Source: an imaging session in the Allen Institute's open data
# Somatostatin cells that work in the gaps between images

Somatostatin (Sst) interneurons are usually described as the inhibition that arrives with a stimulus. On average they switch on with a familiar picture and go quiet when it fails to appear. In this small patch of a mouse's anterolateral visual area, only one of five Sst cells behaved that way. A second also needed the pictures, but answered when they disappeared. A third ignored an hour of pictures and then responded to every showing of a film.

The remaining two did the opposite of the class average. They climbed in the pauses between pictures, were cut off by each new one, and kept climbing when a picture was left out. That pattern is the known signature of VIP interneurons, the cells usually cast as the Sst cells' opponents. On a blank screen, one followed running speed and the other followed where the eye pointed. Five cells cannot say how common any of these behaviours is. They do show that neighbours with the same genetic label can be active at opposite moments.

## The circuit and the experiment

Other work has established the basic wiring. Sst cells gather excitation from surrounding pyramidal cells and return inhibition, mostly to their dendrites. Sst and VIP cells inhibit each other, and in primary visual cortex Sst cells favour high contrast while VIP cells favour low contrast (Millman et al., 2020, eLife). With familiar flashed images, VIP cells ramp up between flashes and through omissions (Garrett et al., 2020, eLife). The average Sst cell is driven by the images and dips slightly at omissions (Najafi et al., 2025, iScience). Those Sst measurements came from primary visual cortex and the neighbouring lateromedial area.

The cells here lay in the anterolateral area (AL), a higher visual area, 308 µm deep and so probably near the border of layers 3 and 4. The mouse, an adult male, had been trained to lick when a repeating picture changed and had seen the same eight pictures in 34 earlier sessions. This was its first passive session with them, with no spout and no reward, and only its second session with omissions.

Pictures appeared for 250 ms, separated by 500 ms of grey. An hour held 4,607 flashes, 355 changes of picture and 199 omissions. Five minutes of grey came before and after, followed by ten showings of a 30-second film. Activity was read from a calcium indicator about 11 times a second. It is given as ΔF/F, where 1.0 means a doubling of resting fluorescence.

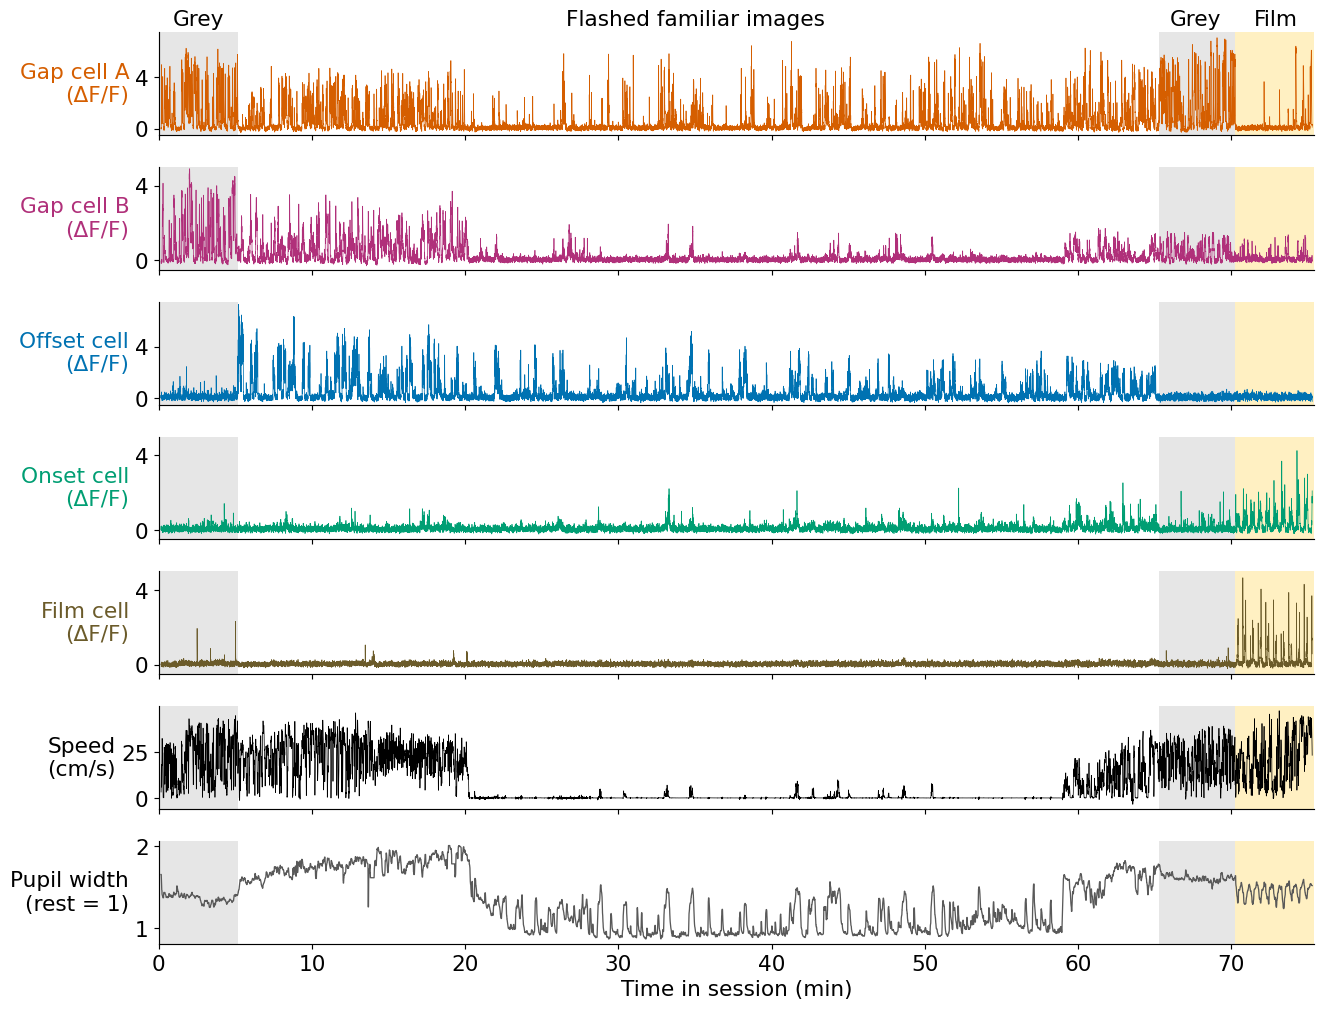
The mouse added an experiment of its own. It ran for the first 20 minutes, sat almost still for 39, and then ran again, so running can be partly separated from the passage of time. Its pupil was about 1.7 times wider when running than at rest. Its eye also moved, in quick jumps called saccades. During the flashes the eye was turned to one side for 75% of running time but only 16% of rest. The figure shows all five cells, named for what they did.

## 1. Four cells divide the flash cycle into three shifts

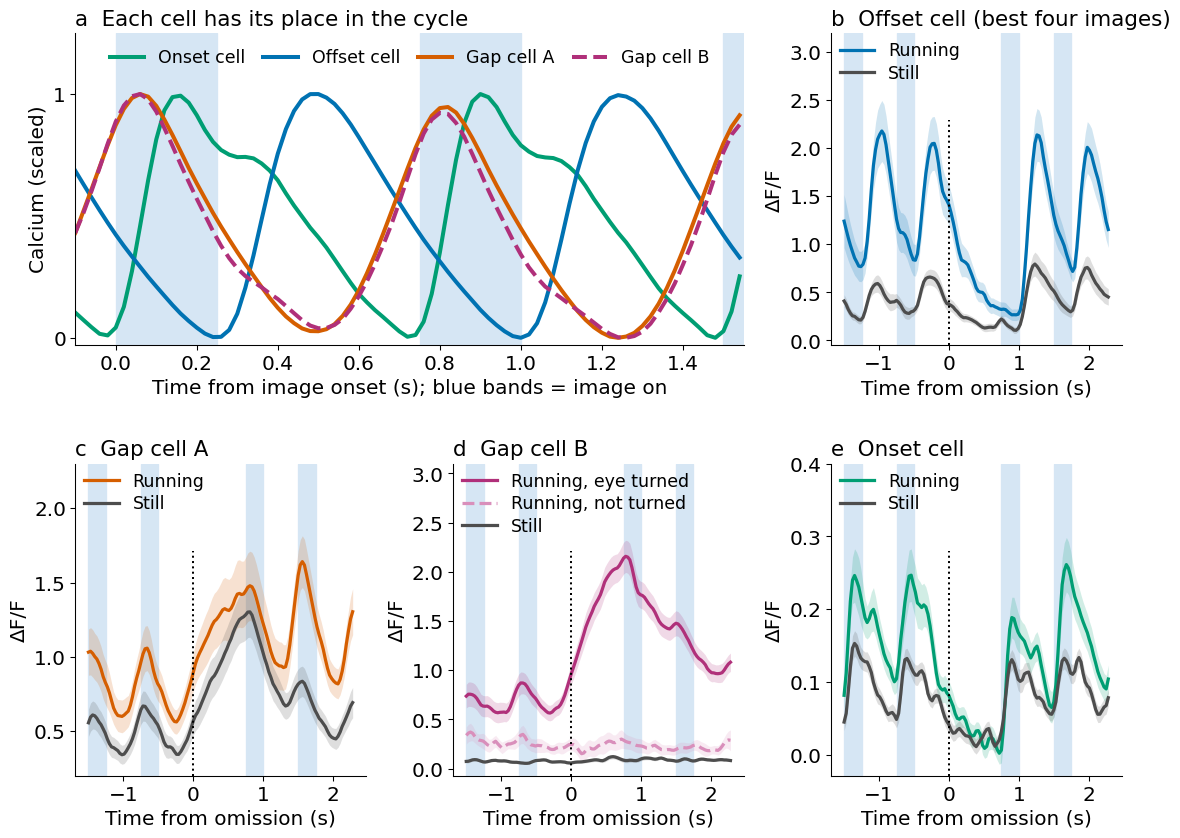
The onset cell went first (panel a). Its calcium began to rise about 50 ms after a picture appeared and was near its peak by 110 ms.

The offset cell did not rise while the picture was on. It started 60 to 80 ms after the picture vanished and peaked about 250 ms into the grey. Neither cell responded to an omitted flash (panels b and e), so both needed a real picture and were not simply keeping time. Since all flashes lasted equally long, a much delayed response to onset cannot be excluded for the offset cell. The surrounding tissue, however, showed two matching waves, about 100 ms after onset and 120 ms after offset.

The two gap cells, A and B, took the last shift. They began to climb about 300 ms into the grey, some 200 ms before the next picture, and turned downward within about 100 ms of its arrival. The climb averaged 0.30 in cell A, ranging from 0.11 to 0.48 with the picture just shown. In cell B it was 0.22 during early running and absent at rest. Cell A kept this timing in the motionless mouse, where 95 of its 116 isolated bursts fell in the last third of the cycle.

The onset and offset cells probably pool different sets of excitatory neurons. The gap cells turn down at about the time the onset cell turns up, which suggests fast, visually driven inhibition. An abrupt loss of excitation would look the same in calcium.

## 2. The gap cells keep climbing when a picture is left out

An omission stretches the grey from 0.5 to 1.25 seconds. Over that extra time cell A gained a further 0.69 (95% interval 0.50 to 0.89), against no net gain over an ordinary cycle. The average hides a patchy response. The cell gained more than 1.0 on about a quarter of omissions, compared with fewer than a tenth of ordinary cycles.

The two cells differed sharply in what they required (panels c and d). Cell A responded whether the mouse ran or sat, gaining 0.65 and 0.80. Cell B gained 0.86 during running and only 0.04 at rest, but running alone was not enough. It gained 1.2 on the 44 running omissions with the eye turned aside, and 0.04 on the other 19, when the mouse was also slower. Its only three large responses at rest came in one spell with the eye turned.

The simplest explanation is that the climb was already under way and nothing arrived to stop it. Calcium did not jump when the picture was due. In cell A it rose at 1.2 per second just before that moment and 1.0 just after, and in cell B at 1.4 and 1.3. Both cells were also very active on the opening grey screen, before any rhythm of flashes had begun. Early omissions brought cell B to about the level that steady grey gave at the same speed and eye position.

Release may not be everything. Firing inferred from the calcium grew two- to threefold through the gap. Late in the session cell B overshot its grey-screen level, reaching 0.7 against 0.4. A rebound from suppression could do that, but so could expectation. Cell A's omission response also grew, from 0.34 in the first half hour to 1.00 in the second. That need not be learning, because within rest its ordinary climb nearly doubled too, from 0.13 to 0.24.

## 3. Running and eye position drive the gap cells, and vision holds them down

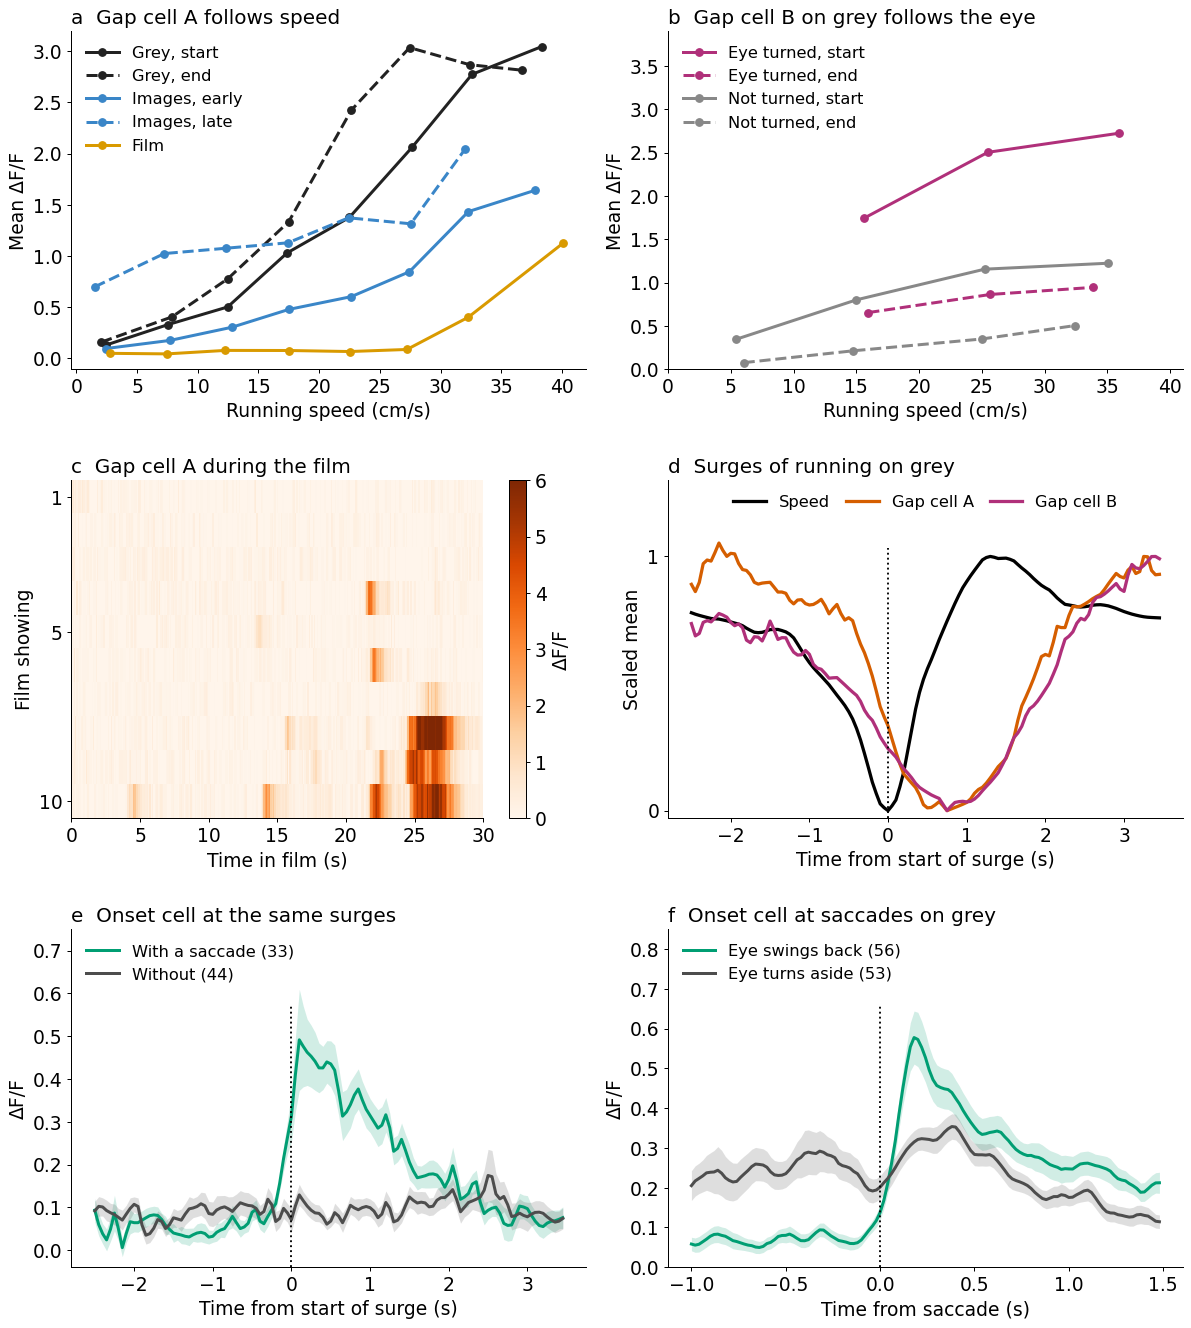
On a grey screen cell A followed running speed (panel a). It averaged 0.1 below 5 cm/s and about 2.8 above 30 cm/s, in both grey periods an hour apart. Its correlation with the speed a moment earlier was 0.64 and 0.53, and cell B's was 0.44 and 0.51. Records shifted in time never exceeded 0.27.

Cell B, however, followed the eye more closely than the legs, correlating with horizontal eye position at 0.60 and 0.68. At a given speed it was about twice as active with the eye turned aside (panel b). Once eye position was allowed for, its correlation with speed fell to 0.19 and 0.26. Cell A kept its link to speed and mildly preferred the opposite eye position. This largely explains why the two tended to take turns at a given speed (correlations of −0.17 and −0.37), so they need not compete. Cell B might receive a signal about eye position or posture, or turning the eye might move the screen's edge across the region it sees.

The film, which has no blank gaps, suppressed both cells. At 20 to 30 cm/s it brought cell A from 2.56 on grey down to 0.06, a fall of 98%, and cell B from 0.43 to 0.21. Flashes at these speeds roughly halved cell A's average, but the eye was also turned further then. At equal speed and eye position they lowered cell A by only about a fifth, too little to be sure of, and cell B by 75% early in the session and 43% late. For cell A, flashes shaped timing more reliably than overall level.

Cell A could still break through the film (panel c). In the last three showings it burst to about 5 or 6 during one late passage, where the surrounding tissue was near its quietest. The mouse ran through that passage at 38 to 42 cm/s, against 6 to 23 cm/s in the first six showings. Speed and repetition rose together, so adaptation to the film may have contributed.

Running is known to excite many Sst cells in primary visual cortex on a grey screen, and to enlarge their responses to large stimuli (Dipoppa et al., 2018, Neuron). The unusual feature here is that vision and running pull in opposite directions. A plausible mechanism is a running-related excitation, perhaps cholinergic, set against inhibition recruited by the image. That cannot be the whole story for cell A, which averaged 0.4 among the flashes of the long rest, more than in slow moments on grey.

## 4. The gap cells lag behind running, and the onset cell answers saccades

The mouse ran in surges separated by brief slowdowns. Across 77 surges on the grey screen, speed was halfway up after 0.45 seconds (panel d). Both gap cells took about 2 seconds, and cell B rose only in surges in which the eye jumped aside. The indicator explains little of this lag, since inferred firing took about 1.6 seconds. The gap cells are therefore poorly placed to start a run. A slow modulatory input, or a high threshold reached late, would fit.

The onset cell peaked just as the mouse set off again, but only if the eye moved (panel e). It rose from 0.06 to 0.41 at the 33 slowdowns that included a saccade, and stayed flat at 44 equally deep ones that did not. It gained 0.42 when the eye swung back, peaking about 0.2 seconds later, and only 0.05 when the eye turned aside (panel f). In primary visual cortex, such direction-specific responses on a grey screen come from the pulvinar, a thalamic nucleus (Miura and Scanziani, 2022, Nature). The same input could reach this cell, or it may simply see the screen's edge sweep past.

## 5. Arousal more than doubles the offset cell's response without any running

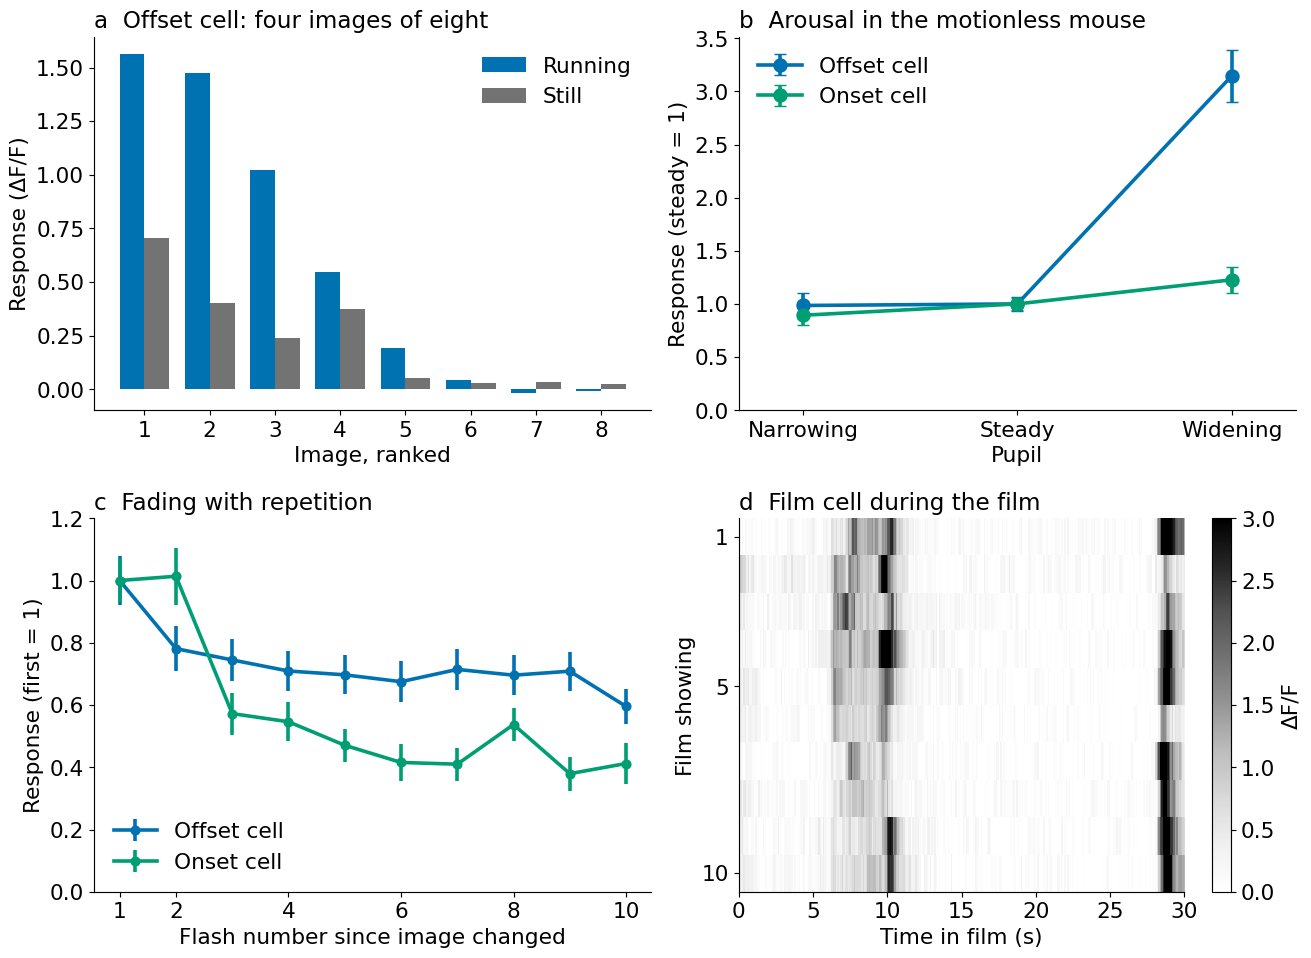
The offset cell was selective (panel a). Four pictures gave a mean response of 0.73 and the other four gave 0.05. This preference repeated in separate halves of the trials (r = 0.94). Running raised the response to the effective pictures from 0.43 to 1.20 and left the preference largely intact (r = 0.90). The response roughly halved when the mouse stopped at 20 minutes and doubled when it started again, which a steady drift could not produce.

Yet the legs were not needed. In the motionless mouse the response was 0.81 while the pupil was widening by more than 2% a second, 0.26 while it was steady and 0.25 while it was narrowing (panel b). The boost was brief, two- to threefold during the widening and weaker a second later. The relation survived allowing for picture, time, gaze, brain motion and pupil size itself, so extra light through a larger pupil is an unlikely cause. The onset cell gained only about a fifth at the same moments.

Arousal seemed to multiply the visual response. In stretches of rest held out for testing, the pictures alone predicted 13% of the offset cell's variation. Adding the rate of pupil widening predicted 18%, and letting it scale the picture responses predicted 24%.

This gain may come on before the animal acts. In the 1.5 seconds before 16 movements out of rest, the pupil had already widened by 9% and the cell's activity had risen from 0.29 to 0.63. That evidence is only suggestive, because the rise was not secure among the 11 cases with an effective picture on the screen (p = 0.08).

Noradrenergic and cholinergic axons in cortex become active around pupil dilations (reviewed by Larsen and Waters, 2018, Frontiers in Neural Circuits). Either could boost this cell or its excitatory inputs. The popular scheme in which arousal recruits VIP cells and so silences Sst cells predicts the wrong sign for it.

## 6. Repetition weakens the onset and offset cells

Even after 34 sessions with these pictures, and with no reward on offer, a change of picture still mattered (panel c). The onset cell's response was 0.16 on the first flash of a new picture and, unexpectedly, just as large on the second. It then dropped to 0.09 and settled near 0.07, or 44% of where it began. The offset cell lost most of what it would lose by the second flash and settled at 68%. The difference arose at rest. During running both kept about two-thirds.

Adaptation in the excitatory cells that feed them is the likely cause. Excitatory synapses onto Sst cells are known to strengthen with repeated use, which might briefly offset a fading input and preserve the onset cell's second response. That is a guess, and the second response was relatively stronger in running than at rest. The gap cells showed no burst at a change. Cell A's activity in the next two gaps dipped by about a fifth, as expected if a fresh picture suppresses it more.

## 7. A cell that ignored the pictures responded to every showing of the film

The film cell produced one large calcium transient, above 1.0, in the whole hour of flashes. Its mean response to a flash was under 0.01, with no reliable preference among pictures. In five minutes of film it produced 25 such transients. They were concentrated in two passages, at about 6 to 11 seconds and 28 to 30 seconds, and both passages worked on all ten showings (panel d). The average response peaked at 3.0, and odd and even showings agreed closely (r = 0.94).

The film came last, but the cell had not simply drifted into view. It had fired twice on the opening grey screen, was silent through the final minutes of flashes, and responded on the very first showing.

The onset cell also did far better with the film, peaking at 2.0. The offset cell, the best responder to flashes, stayed below 0.3. AL is generally thought to favour fast-changing, coarse patterns, so the film cell may pool motion-sensitive neurons that still pictures barely excite. The film was also longer-lasting and less familiar than the flashes, and these explanations cannot be separated here.

## How far the evidence goes

The main patterns belong to the cells themselves. Glow from the surrounding tissue rose by only 3 to 11% as much as the gap cells did at omissions. Rapid sideways brain motion correlated with each cell at less than 0.1. Gap cell B and the offset cell touch each other, yet they peak at different phases and respond oppositely to omissions and to steady grey, so they are not one cell counted twice.

The focus probably did drift. Resting brightness changed by up to a quarter, upward in two cells and downward in three, and cell B's bursts shrank to about a third of their early size. Comparisons between neighbouring periods are therefore safer than comparisons across the hour. Several dim cell bodies in the field were not measured, so these five probably over-represent active cells.

The identity of the gap cells remains open. Sst subtypes differ in whether running or quiet states favour them (Bugeon et al., 2022, Nature). This mouse line also labels some fast-spiking parvalbumin cells, about 6 to 10% of labelled neurons (Hu et al., 2013, Frontiers in Neural Circuits). No molecular type was confirmed here.

If the gap cells are ordinary dendrite-targeting Sst cells, a missing picture does not simply lift Sst inhibition in this part of AL. It shifts that inhibition from the cells that pictures drive to the cells that pictures suppress, and which of the latter take part varies with running and eye position. Whether the two groups inhibit each other, and whether they contact the same pyramidal cells, are the questions this session leaves.

